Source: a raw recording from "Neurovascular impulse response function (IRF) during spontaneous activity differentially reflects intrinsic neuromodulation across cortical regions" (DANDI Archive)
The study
The authors image the dorsal cortex of awake, head-fixed mice through a wide-field microscope during spontaneous activity, with pupil, whisking and body movement. They ask whether the coupling between neuronal activity and blood vessels depends on neuromodulation and arousal, and how it differs across cortical regions.

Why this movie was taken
It is one of many resting recordings, not chosen for what it shows. Female Thy1-jRGECO1a mouse Thy1_301, no stimulus; one hemisphere, front up, midline at left. Four simultaneous panels of the same field, brighter meaning more, left to right: neuronal calcium (jRGECO1a), norepinephrine (GRAB-NE), total hemoglobin (blood volume), deoxyhemoglobin. All are processed changes from baseline; contrast is fixed per panel. The excerpt lasts 37.4 s (188 frames, about 0.2 s apart, each averaging two), from the half of the run with most variable pupil size. Pupil diameter (run median 0.22 of eye diameter) goes from 0.22 to about 0.42 at 4.5-9 s, is back to 0.25 by 12-15 s and ends at 0.18; whisking is highest in the first 10 s. Single cells are not resolved; vessel outlines or dimming in panels 1-2 can be artefacts. No motion or bleaching correction was added; scale not recorded.

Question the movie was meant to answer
How do calcium, norepinephrine and hemoglobin signals vary over time and across the cortex, and relative to one another, as arousal changes spontaneously?

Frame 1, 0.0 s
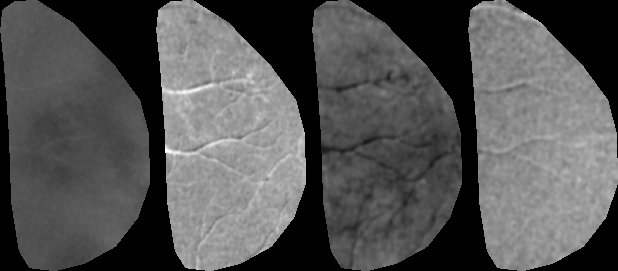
The system is one hemisphere of awake mouse cortex, where neurons, noradrenergic axons and blood vessels share the same tissue. Thy1-driven jRGECO1a reports calcium, mostly in excitatory neurons, while GRAB-NE reports norepinephrine released by axons from the locus coeruleus, a brainstem nucleus whose firing rises with arousal. From other work, active neurons and astrocytes signal arterioles to dilate, so total hemoglobin rises about a second later, and the inflow of oxygenated blood usually washes out deoxyhemoglobin. Norepinephrine can oppose this by constricting vessels through adrenergic receptors on their smooth muscle, besides changing neuronal firing. The recording asks how these influences combine when arousal shifts by itself.

At the start the pupil is at its run median, so arousal is moderate. Calcium is low and nearly even, slightly lower in central and posterior cortex, with no region strongly active. Norepinephrine is intermediate and diffuse. Blood volume is low, most clearly in two large vessels that run to the midline and in branches entering from the lateral edge. The midline vessels are probably veins draining to the midline sinus, so they may simply be receiving little blood; the lateral branches are probably arterioles that are relatively constricted. Deoxyhemoglobin is nearly uniform; the paired light and dark vessel edges probably reflect slight tissue shift. The same vessels stand out in GRAB-NE, probably through residual hemoglobin absorption rather than local norepinephrine release.

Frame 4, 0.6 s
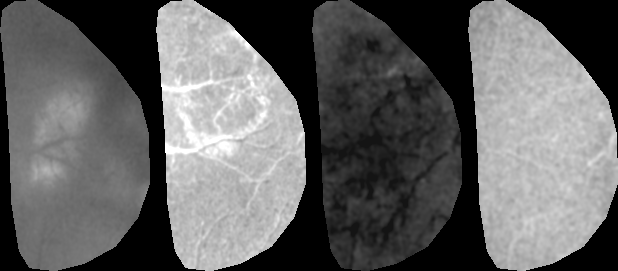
Neurons in medial-central cortex, probably motor and limb somatosensory areas, become active together: calcium begins to rise at 0.4 s and jumps by 0.6 s, by about 5% dF/F from its starting level, in two neighbouring patches. The dark line between them is probably an overlying vessel absorbing light, so this may be one active region. Such abrupt, regional onset fits the start of a movement or whisking bout, and mean whisking over the first 1.5 s is somewhat above the run median.

GRAB-NE rises more diffusely after 0.2 s, suggesting broad locus coeruleus release, but its brightest loops follow vessels and probably reflect reduced blood absorption. Blood volume is already falling before the calcium jump, especially around central vessels and posterior branches, so this fall cannot be a response to that activity. Noradrenergic constriction could contribute, as could decay of an earlier dilation. Deoxyhemoglobin rises between 0.4 and 0.6 s, consistent with reduced inflow.

The anterior midline vein stops standing out by 0.2 s because the tissue around it loses blood too; the vein itself does not refill.

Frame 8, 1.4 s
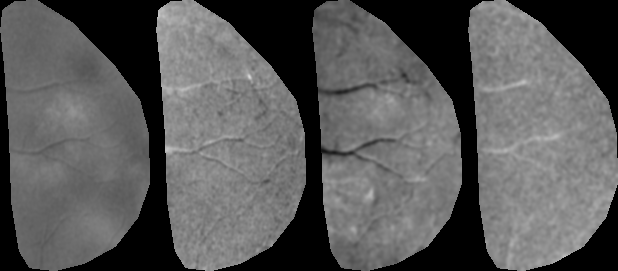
Blood volume reverses and refills across the hemisphere within about 0.6 s. The rise starts around 0.8-1.0 s, soon after the calcium burst, and by 1.4 s is strongest in small central and posteromedial patches, partly overlapping the earlier active areas. This fits arteriolar dilation following activity, but the rise extends well beyond those areas, so a shared arousal or systemic drive probably contributes. Deoxyhemoglobin rises until about 1.0 s, then falls by 1.4 s, consistent with oxygenated inflow.

The large vessels reaching the midline stay low in blood volume yet high in deoxyhemoglobin, as expected of draining veins that still carry little, poorly oxygenated blood.

Calcium activity is brief: the medial patches fade, a lateral patch appears at about 1.0 s and fades, and posterior, probably visual, cortex is faintly raised at 1.4 s.

GRAB-NE drops abruptly between 1.0 and 1.2 s, faster than norepinephrine clearance and sensor unbinding should allow. Since it falls as blood refills, the earlier rise was probably partly hemoglobin or movement artefact, weakening my claim of broad release.

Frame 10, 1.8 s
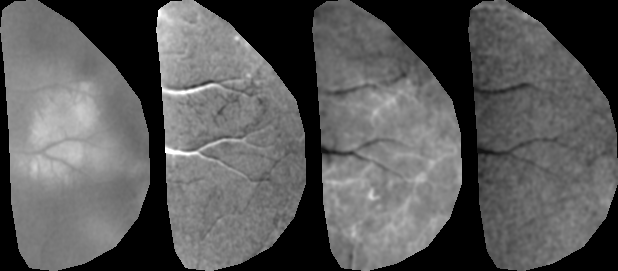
Neurons in medial-central cortex, probably limb sensorimotor areas, fire a second, stronger burst. Calcium jumps by 1.6 s across the same area as at 0.6 s and stays high at 1.8 s, about twice the first burst, while anterior and posterior cortex change much less. This regional recruitment fits renewed movement: mean whisking in this 1.5 s period is about twice the run median.

Blood volume keeps rising, now along fine branching vessels in central, lateral and posterior cortex. These are probably dilating pial arterioles; their filling began before this burst and spreads beyond it, so it more likely reflects earlier activity or a shared arousal drive.

Deoxyhemoglobin falls across the hemisphere by 1.6 s, and the midline-draining veins switch from high to low by 1.8 s. This fits oxygenated blood reaching the veins and supports their identification, but so abrupt a drop may include movement artefact. GRAB-NE brightens mainly along these veins, probably because they absorb less light; tissue changes little, so broad norepinephrine release is not established.

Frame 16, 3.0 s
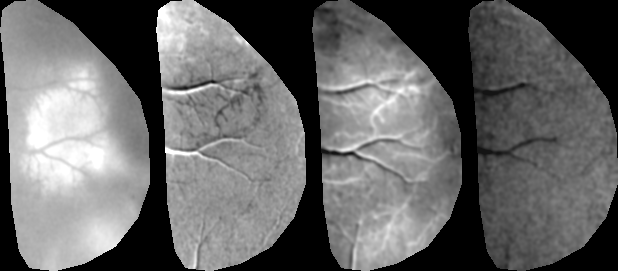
Neurons now hold their activity rather than firing a brief burst. Calcium in medial-central sensorimotor cortex climbs until 2.4 s, dips slightly at 2.6 s, then reaches its highest level so far at 3.0 s, about 12% dF/F. Posterior, probably visual, cortex joins at 2.0 s in two patches, reaching about 8% at 2.2-2.4 s and again at 3.0 s, while anterior cortex rises only modestly. This widening recruitment fits prolonged movement and rising arousal: whisking is raised and the pupil has already begun to dilate.

Blood volume does not simply follow: it falls in anterior cortex and fades posteriorly by 2.4 s, then fills branching vessels in central and later posterior cortex by 3.0 s. Those branches are probably arterioles dilating about a second after activity intensified. Deoxyhemoglobin stays low in the draining veins and dips further in tissue, consistent with oxygenated inflow exceeding consumption.

GRAB-NE darkens along the filling branches and brightens where anterior blood volume falls, as hemoglobin absorption predicts. Posterior tissue, however, is brighter at 3.0 s than at 1.8 s although it holds more blood, the opposite of absorption, so norepinephrine is probably rising. Paired vein edges still suggest tissue shift.

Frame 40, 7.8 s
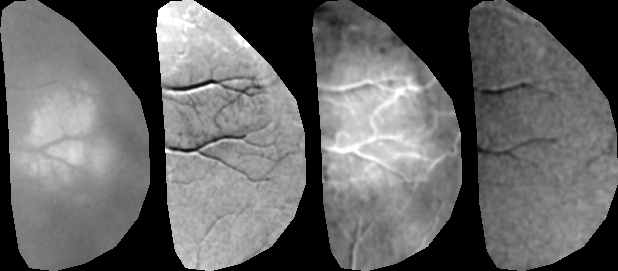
Arousal climbs to its peak, with the pupil near its widest from about 4.5 s, and the hemisphere shifts from widespread dilation to regionally different blood supply. Sensorimotor neurons peak around 3.8 s, settle lower, then burst again to almost the same level at 6.6 s, when posterior calcium, which had faded by 6.0 s, briefly returns. Branches entering from the lateral edge, probably arterioles, fill most strongly around 4.6-4.8 s, consistent with dilation lagging activity by about a second.

Blood volume then falls, in anterior and posterior cortex from about 5 s and over the active region too by 6.8 s. It stays higher there, and refills by 7.4 s, about 0.8 s after the 6.6 s burst, as neurovascular coupling predicts; posterior blood returns with it.

GRAB-NE brightens anteriorly by 5.4 s and widely by 7.0 s. Blood loss exaggerates this, but at 7.8 s posterior tissue is about 1% dF/F brighter than at 1.4 s with similar blood volume, so norepinephrine release is likely. Noradrenergic constriction could therefore dominate where neurons are quieter, while local activity sustains dilation; fading posterior activity could also contribute.

The midline-draining veins are fuller by 7.8 s. Their deoxyhemoglobin remains low, though rising, consistent with continued oxygenated outflow.

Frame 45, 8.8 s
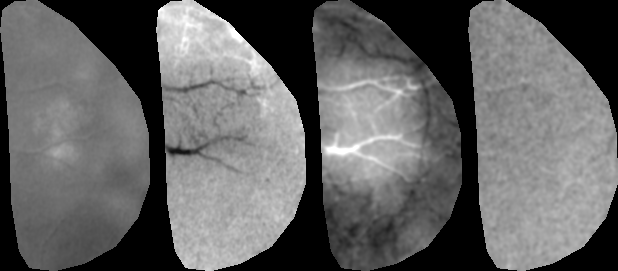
Sensorimotor cortex is leaving its active state while its blood supply contracts from the edges inward. Calcium there stays high until 8.4 s, then falls sharply to a small residual patch by 8.8 s; a posterolateral patch flares briefly at 8.0 and 8.4 s. This fits the end of a movement bout.

Blood volume is already falling laterally and posteriorly by 8.2-8.4 s, so the calcium drop cannot have started it. Lateral and anterior branches turn dark by 8.8 s, as constricting arterioles would, while the midline-draining veins stay full. Noradrenergic constriction is plausible with the pupil still dilated, and lingering dilation may protect the central region. Deoxyhemoglobin returns toward baseline, consistent with slowing inflow, though its last step is abrupt enough to include movement artefact.

GRAB-NE dims suddenly at 8.0 s without a matching blood change and recovers by 8.4 s, too fast for norepinephrine clearance, so this dip is probably movement or optical artefact. It then brightens as blood leaves, so reduced absorption explains part of the rise. Yet posterior GRAB-NE at 8.8 s is about 1% dF/F brighter than at 0.2 s, when blood volume was lower still, so norepinephrine is probably still raised.

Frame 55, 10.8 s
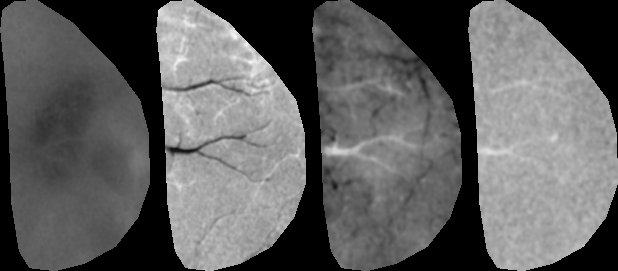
The active state has ended, and the hemisphere's blood supply is evening out as the pupil begins to constrict. Sensorimotor neurons lose their last raised patch by 9.2 s; from 9.4 s their calcium falls below that of anterior and lateral cortex, and from about 10 s below posterior cortex too, deepening to 10.8 s. Local blood is leaving too, so absorption cannot explain this dimming; withdrawal of movement-related drive or active inhibition probably does. A posterolateral patch flares only briefly at 10.2 s.

Central blood volume declines gradually, lagging the calcium fall, as expected when arterioles lose their dilating signal. Posterior and anterior cortex partly refill by 10.2-10.8 s without sustained local activity, consistent with constriction relaxing as arousal falls. Deoxyhemoglobin rises across the tissue by 9.8 s and in the midline-draining veins, which still hold extra blood, so slower inflow probably allows more oxygen extraction.

GRAB-NE's anterior-central contrast fades as blood volume evens out, so much of that pattern was probably absorption. The overall level is different: posterior signal dims little despite refilling, and at 10.8 s is about 1% dF/F above its level at 1.2 s with similar blood volume. Norepinephrine therefore probably stays raised while the pupil narrows.

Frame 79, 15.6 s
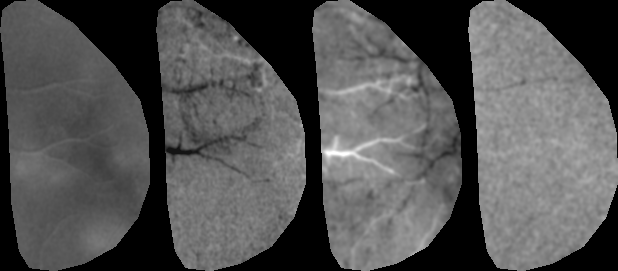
Norepinephrine leaves its raised level, and the hemisphere passes from renewed constriction to broad refilling. GRAB-NE stays high until 13.0 s, then drops by roughly 2% dF/F by 13.6-14.0 s as blood returns. Much of that step is absorption, but not all: at 15.6 s posterior GRAB-NE is about 1.6% dimmer than at 7.8 s with similar blood volume, and it does not rebound as blood slips back from its 14.0-14.8 s level. Norepinephrine was therefore probably high during arousal and is now low.

Anterior and central arterioles first empty further, most deeply at 12.4-12.8 s, so the anterior relaxation I noted at 10.8 s did not last. Central constriction fits the local calcium deficit, but anterior calcium flickers up at 11.6-12.6 s, suggesting lingering noradrenergic or systemic constriction. Deoxyhemoglobin meanwhile rises, especially in the draining veins, consistent with slow flow.

Posterior blood begins returning by 13.0 s, before calcium rises there at 14.0 s; the whole hemisphere then fills, and deoxyhemoglobin falls. Fading constriction probably contributes alongside neuronal activity. Central calcium dips again at 14.6-14.8 s, recovers briefly at 15.2-15.4 s, and falls back. The lateral arteriole tree narrows from about 14.4 s and is well emptied by 15.6 s, with anterior branches following.

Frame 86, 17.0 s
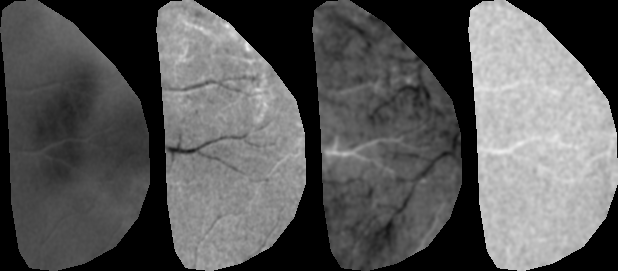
The cortex swings back into constriction, this time across the hemisphere and at low arousal. Neurons fall quiet first: the posterior calcium patch fades by 15.8 s, an anterolateral one lasts only until 16.0 s, and sensorimotor calcium sinks from 15.8 s to a deep trough at 16.4-16.6 s. Local blood loss should brighten jRGECO1a, so this silencing is probably real.

Blood volume slips from about 16.0 s and drops steeply from 16.4 s, and the branching arterioles entering from the lateral edge darken toward posterior cortex. Some were narrowing before the calcium fall, and constriction spreads far beyond the quiet region, so lost neuronal drive can only contribute; spontaneous oscillation of vessel tone (vasomotion) is plausible. Deoxyhemoglobin climbs in tissue and draining veins, fitting slower flow and greater oxygen extraction; the veins empty less than arterioles.

GRAB-NE brightens as blood leaves, as absorption predicts. At 17.0 s posterior tissue has as little blood as at 9.4 s, yet its GRAB-NE is about 0.8% dF/F dimmer, so norepinephrine has probably fallen since the pupil was wide and this rise need not be a new pulse.

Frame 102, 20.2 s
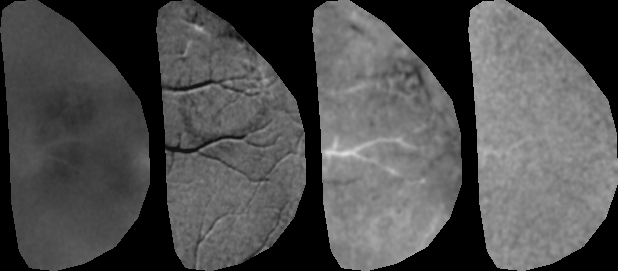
Blood returns to the whole hemisphere before sensorimotor neurons recover, so renewed local activity cannot have started this refilling. Sensorimotor calcium stays deeply reduced through 19.2 s, yet blood volume is already rising by 17.6 s and peaks near 18.4 s, most clearly in posterior cortex, while anterolateral arterioles stay dark. Brief anterolateral activity at 17.6-18.0 s is too local to explain so broad a rise. Relaxation of arteriolar tone after the preceding constriction is more likely, fitting vasomotion. Blood then eases and holds at an intermediate level to 20.2 s.

Deoxyhemoglobin peaks around 17.6 s, especially in the midline-draining veins, then falls by 18.6 s and reaches its low by 20.2 s after a pause at 19.0-19.8 s. Oxygenated inflow probably needs about a second to clear blood depleted during slow flow; those veins remain full in total hemoglobin as their deoxyhemoglobin drops.

Sensorimotor calcium jumps up at 19.4 s without a clear local blood loss, so this is probably real activity, but it sags again by 20.0-20.2 s, so the recovery is only partial. GRAB-NE dims as blood refills, supporting absorption as the main cause of its 17.0 s brightening.

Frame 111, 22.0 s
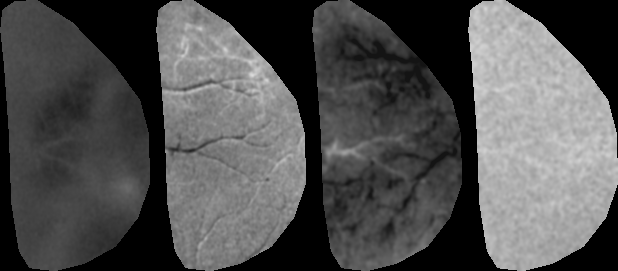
The hemisphere constricts again about 5 s after the 17.0 s episode, around another sensorimotor silence. Sensorimotor neurons recover only until 20.4 s. Their calcium falls again by 20.8 s and stays low through 22.0 s, while lateral patches flare briefly. Blood volume is still high when this silence begins, so greater absorption does not readily explain it.

The arteriole entering from the lateral edge is already emptying by 20.2-20.4 s, before this silence, and narrows gradually. Between 21.6 and 22.0 s its whole tree and the anterior branches empty steeply. Lost neuronal drive may add to this later step at a lag of about a second, but it did not start the constriction, which is hemisphere-wide. With troughs near 12.4, 17 and 22 s, a recurring oscillation in vessel tone looks more likely, perhaps entrained by neuronal activity.

A posterior vein fills from 20.8 s as arterioles narrow, and the midline-draining veins remain relatively full at 22.0 s, probably because venous volume lags. Deoxyhemoglobin rises broadly, fitting slower inflow. GRAB-NE brightens as blood leaves, so absorption can explain much of it; with arousal low, norepinephrine release remains unproven.

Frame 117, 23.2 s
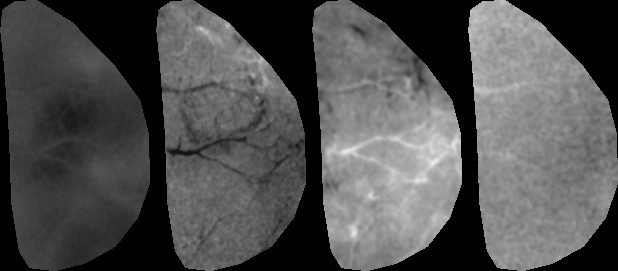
The vessels enter another dilation, about 5 s after the last, while sensorimotor neurons slip back into silence. Their calcium recovers only briefly at 22.2-22.4 s, then sinks from 22.6 s into two deep patches by 23.2 s. Blood volume nevertheless rises steeply from 22.6 s across central and posterior cortex. The brief recovery, or lateral activity at 22.0-22.2 s, may have helped trigger this, but a hemisphere-wide tone oscillation fits its breadth better.

The lateral arteriole loses its darkness by 22.8 s and brightens at its entry by 23.2 s, consistent with relaxation; anterior arterioles recover later, so the timing differs regionally. Deoxyhemoglobin climbs until 22.6-22.8 s, especially in draining veins, then falls broadly as fresh blood arrives. The posterior branches of those veins fill meanwhile.

GRAB-NE dims as blood returns yet stays bright anterolaterally where blood remains low, again favouring absorption. A loop around the quiet sensorimotor area turns from bright to dark without a clear blood-volume counterpart, so its origin is uncertain.

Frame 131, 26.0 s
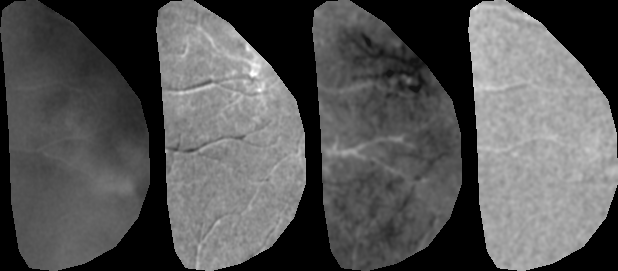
The dilation ends in two steps, making a fixed 5 s vascular rhythm less convincing. Blood volume falls from 23.4 to 23.8 s, holds near an intermediate level through about 25.2 s, then drops steeply to 26.0 s. The lateral arteriole loses its fullness by 24.6 s, pauses, then darkens as anterior branches and posterior cortex empty.

Sensorimotor neurons are silent when each fall begins. Their calcium stays low at 23.2-23.6 s, recovers sharply at 23.8 s in the very frame where blood has just dropped, fades with a lateral flare at 24.2 s, then sinks from 25.0 s to a brief, deepest trough at 25.6 s. The lag from silence to blood loss differs, about 0.8 s in the first step and only 0.2-0.4 s in the second, and constriction again extends well beyond the silent area. Neuronal activity may help time vessel tone, but a shared drive remains likely.

Deoxyhemoglobin in the draining veins dips at 23.4-23.6 s, about a second after refilling began, as oxygenated blood would arrive. It rises broadly by 24.2-24.6 s, eases, and rises again by 26.0 s, consistent with slower inflow. GRAB-NE brightens at 26.0 s with blood loss and paired vessel edges, so absorption and tissue shift probably contribute; norepinephrine release remains unproven.

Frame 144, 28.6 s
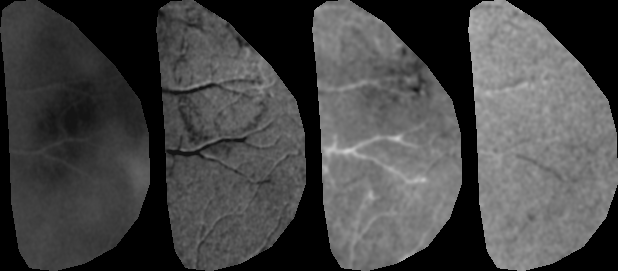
The hemisphere dilates again while sensorimotor neurons mostly stay quiet, which argues against any simple link between their silence and constriction. Their calcium, partly recovered at 26.0-26.2 s, sinks by 26.4-26.8 s, deepens anteriorly at 27.2 s, recovers by about half at 27.6 s, then deepens again by 28.6 s. Yet blood volume climbs from 26.4 s to about 28.2 s, first in posterior and lateral cortex, with anterior arterioles following by 27.8 s. The sensorimotor and posterolateral activity at 25.8-26.2 s could have helped trigger this, and a strong posterolateral flare at 27.4-27.6 s could have added to its last stage, but the breadth favours a shared change in arteriolar tone. One anterolateral arteriole cluster stays dark, so relaxation is uneven. By 28.6 s blood is starting to leave again.

Deoxyhemoglobin stays high in tissue and draining veins until about 27.6 s, then falls; by 28.6 s a posterior vein branch drops below tissue while full of blood, consistent with arriving oxygenated blood.

GRAB-NE dims as blood fills. The dark loop around the quiet area returns, as at 23.2 s during refilling, so it follows blood rather than a local norepinephrine loss, though no blood-volume line matches it.

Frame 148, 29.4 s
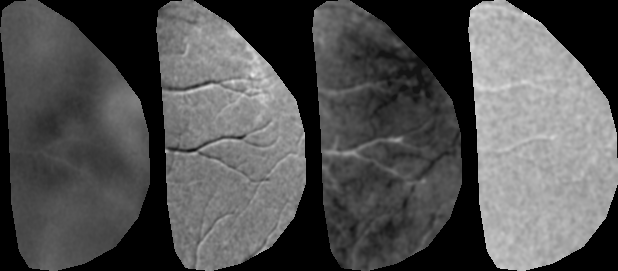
The hemisphere swings from dilation to steep constriction within about a second, while sensorimotor neurons pass a deep silence. Their calcium bottoms at 28.6-28.8 s and partly recovers by 29.4 s. Blood volume, highest at about 28.2-28.4 s, is already slipping at 28.6 s and falls steeply after 28.8 s in anterior and posterior cortex. By 29.4 s the lateral arteriole tree and posterior branches have emptied. Blood starts to leave as the calcium trough forms, not a second after it, so this silence is unlikely to have driven the constriction; the breadth again favours a shared drive on arteriolar tone. Coming only about 3.5 s after the 26 s trough, this is not a fixed rhythm.

Lateral neurons flare at 29.0 and 29.4 s. Blood loss may inflate calcium generally, but such local patches probably reflect real activity, too recent to have driven dilation yet.

Deoxyhemoglobin climbs in tissue by 29.2 s and in the still-full draining veins by 29.4 s, consistent with slower inflow. GRAB-NE brightens most anterolaterally, where blood is lowest, and its dark loop disappears, supporting absorption by blood. Norepinephrine release could add to this but cannot be separated.

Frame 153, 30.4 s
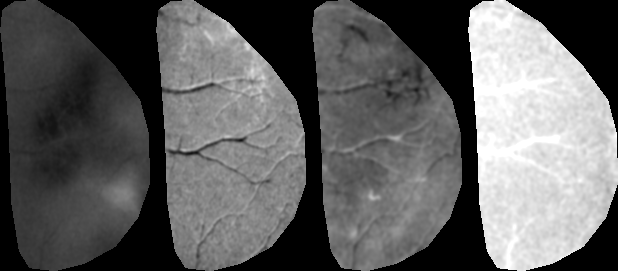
The hemisphere starts refilling while sensorimotor neurons fall silent again, so local activity cannot explain this dilation. Their calcium drops from 29.8 s and spreads anterolaterally by 30.0 s, yet blood volume, lowest until about 29.8 s, rises from 30.0 s, most clearly in posterior and lateral cortex. The lateral flare of 29.0-29.4 s could have contributed at the usual one-second lag; the posterolateral activity, which grows from 29.8 s, is too recent to start it. One anterolateral arteriole cluster stays dark, so relaxation is again uneven.

Deoxyhemoglobin climbs steeply to 30.2 s in tissue and draining veins, probably because blood slowed during constriction gave up more oxygen and fresh inflow has not yet washed it out. The anterior vein meanwhile loses volume after the arterioles did, consistent with venous lag.

GRAB-NE brightens anteriorly around the blood-poor vessels by 29.6-30.0 s, then eases as blood returns, again favouring absorption. Vein edges fade and reappear, probably through tissue shift.

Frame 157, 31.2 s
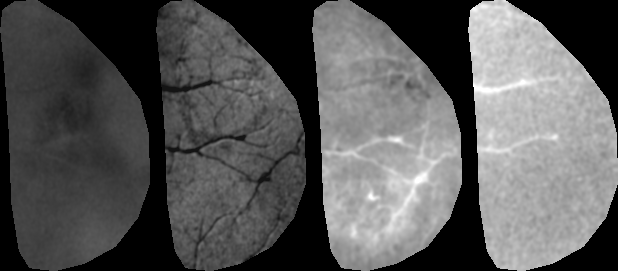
The hemisphere moves from early refilling into strong dilation, and recent neuronal activity now probably adds to the shared vascular drive. The posterolateral neurons active since 29.8 s are most active around 30.4 s, then fade by 30.8 s, before most local filling, so absorption alone does not explain their quieting. Blood volume climbs gradually, then steeply after 30.8 s: the lateral arteriole tree fills from its entry through its junction into posterior cortex by 31.2 s. That place and lag of about a second fit neurovascular coupling, but anterior cortex fills too while sensorimotor calcium only partly recovers. The anterolateral arteriole cluster relaxes last, losing much of its darkness.

Deoxyhemoglobin falls across tissue from about 30.8 s and clears from posterior vein branches, while the main midline-draining veins stay raised, as expected if oxygenated blood reaches tissue before the larger veins.

GRAB-NE dims widely, and the filling lateral tree turns dark, so absorption is a major cause; norepinephrine withdrawal cannot be separated.

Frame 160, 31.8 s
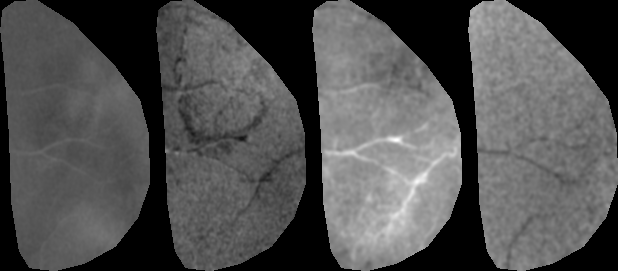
Oxygen-rich blood now reaches the large veins, completing the washout that began in tissue by 31.2 s. Deoxyhemoglobin falls hemisphere-wide. The posterior midline-draining vein and its lateral branch go from well above tissue at 31.2 s to below it by 31.8 s, while still full of blood. The anterior vein clears later, only to about tissue level, and regains volume at 31.8 s, fitting later anterior arteriolar relaxation. Inflow therefore exceeds oxygen use, although so abrupt a drop may include movement artefact.

Dilation is levelling off: the lateral arteriole tree stays full, but posterior filling eases from 31.6 s. Sensorimotor calcium recovers, a lateral patch flares briefly at 31.6 s, and posterior neurons become more active by 31.8 s, too late to have caused this dilation.

The veins lose their GRAB-NE darkness as deoxyhemoglobin clears, again favouring absorption. The dark loop persists without a matching blood-volume line, so although it comes and goes with dilation, its exact origin is uncertain.

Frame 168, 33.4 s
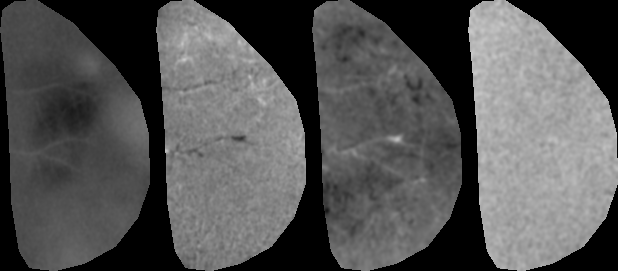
The hemisphere constricts again, but arterioles empty in sequence rather than together. Anterior arterioles are dark by 32.4 s and darkest around 32.6-33.2 s, while the lateral tree empties gradually through 33.4 s. Sensorimotor calcium only begins to sink after 32.4 s and is deepest at 33.0-33.2 s, so this silence cannot have started the anterior constriction; a shared change in arteriolar tone is more likely.

Posterolateral neurons peak around 32.0 s and quiet by 32.4 s, and nearby tissue keeps its blood until about 32.8 s while medial posterior cortex is already emptying. That fits local activity briefly sustaining dilation against the wider constriction.

Deoxyhemoglobin rises broadly, and the draining veins climb to tissue level by 33.2 s, consistent with slowing inflow; they still hold extra blood, as venous lag predicts.

GRAB-NE brightens along the emptied anterior arterioles, then widely, so absorption again explains much of it. The dark loop outlasts the start of constriction, fading only by 33.2-33.4 s; its origin remains unclear.

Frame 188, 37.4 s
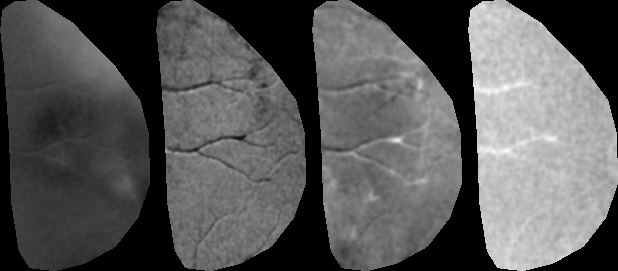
The cortex runs one more full dilation-constriction cycle and begins another, with the pupil at its smallest. Blood volume rises hemisphere-wide from 33.8 s to a peak at 34.6 s. It follows a brief rise of sensorimotor and posterior calcium at 33.6 s, but sensorimotor neurons are quiet again for most of the refilling. Blood then falls. Anterior arterioles are already dark by 35.4 s, as sensorimotor calcium is only starting its slide to a trough at 36.4 s, so that silence did not start this constriction. The lateral tree stays dark until 36.8 s, although anterior vessels are refilling by then, and loses its darkness by 37.4 s. The lateral flares at 36.0 s could have helped trigger refilling, but the raised anterior calcium at 37.4 s comes too late.

Deoxyhemoglobin peaks early in refilling, clears by 34.8 s, and climbs again from about 35.4 s. The draining veins are still loaded at 37.4 s, so washout has not yet arrived.

Within these cycles GRAB-NE mirrors blood volume inversely, as absorption predicts. Its overall level tells more: at similar blood volume it was 1-2% dF/F brighter while the pupil was wide than now, so norepinephrine was probably high then and is low here. High arousal thus accompanied sustained sensorimotor activity, and low arousal brings repeated, irregular vascular swings only loosely tied to local calcium.

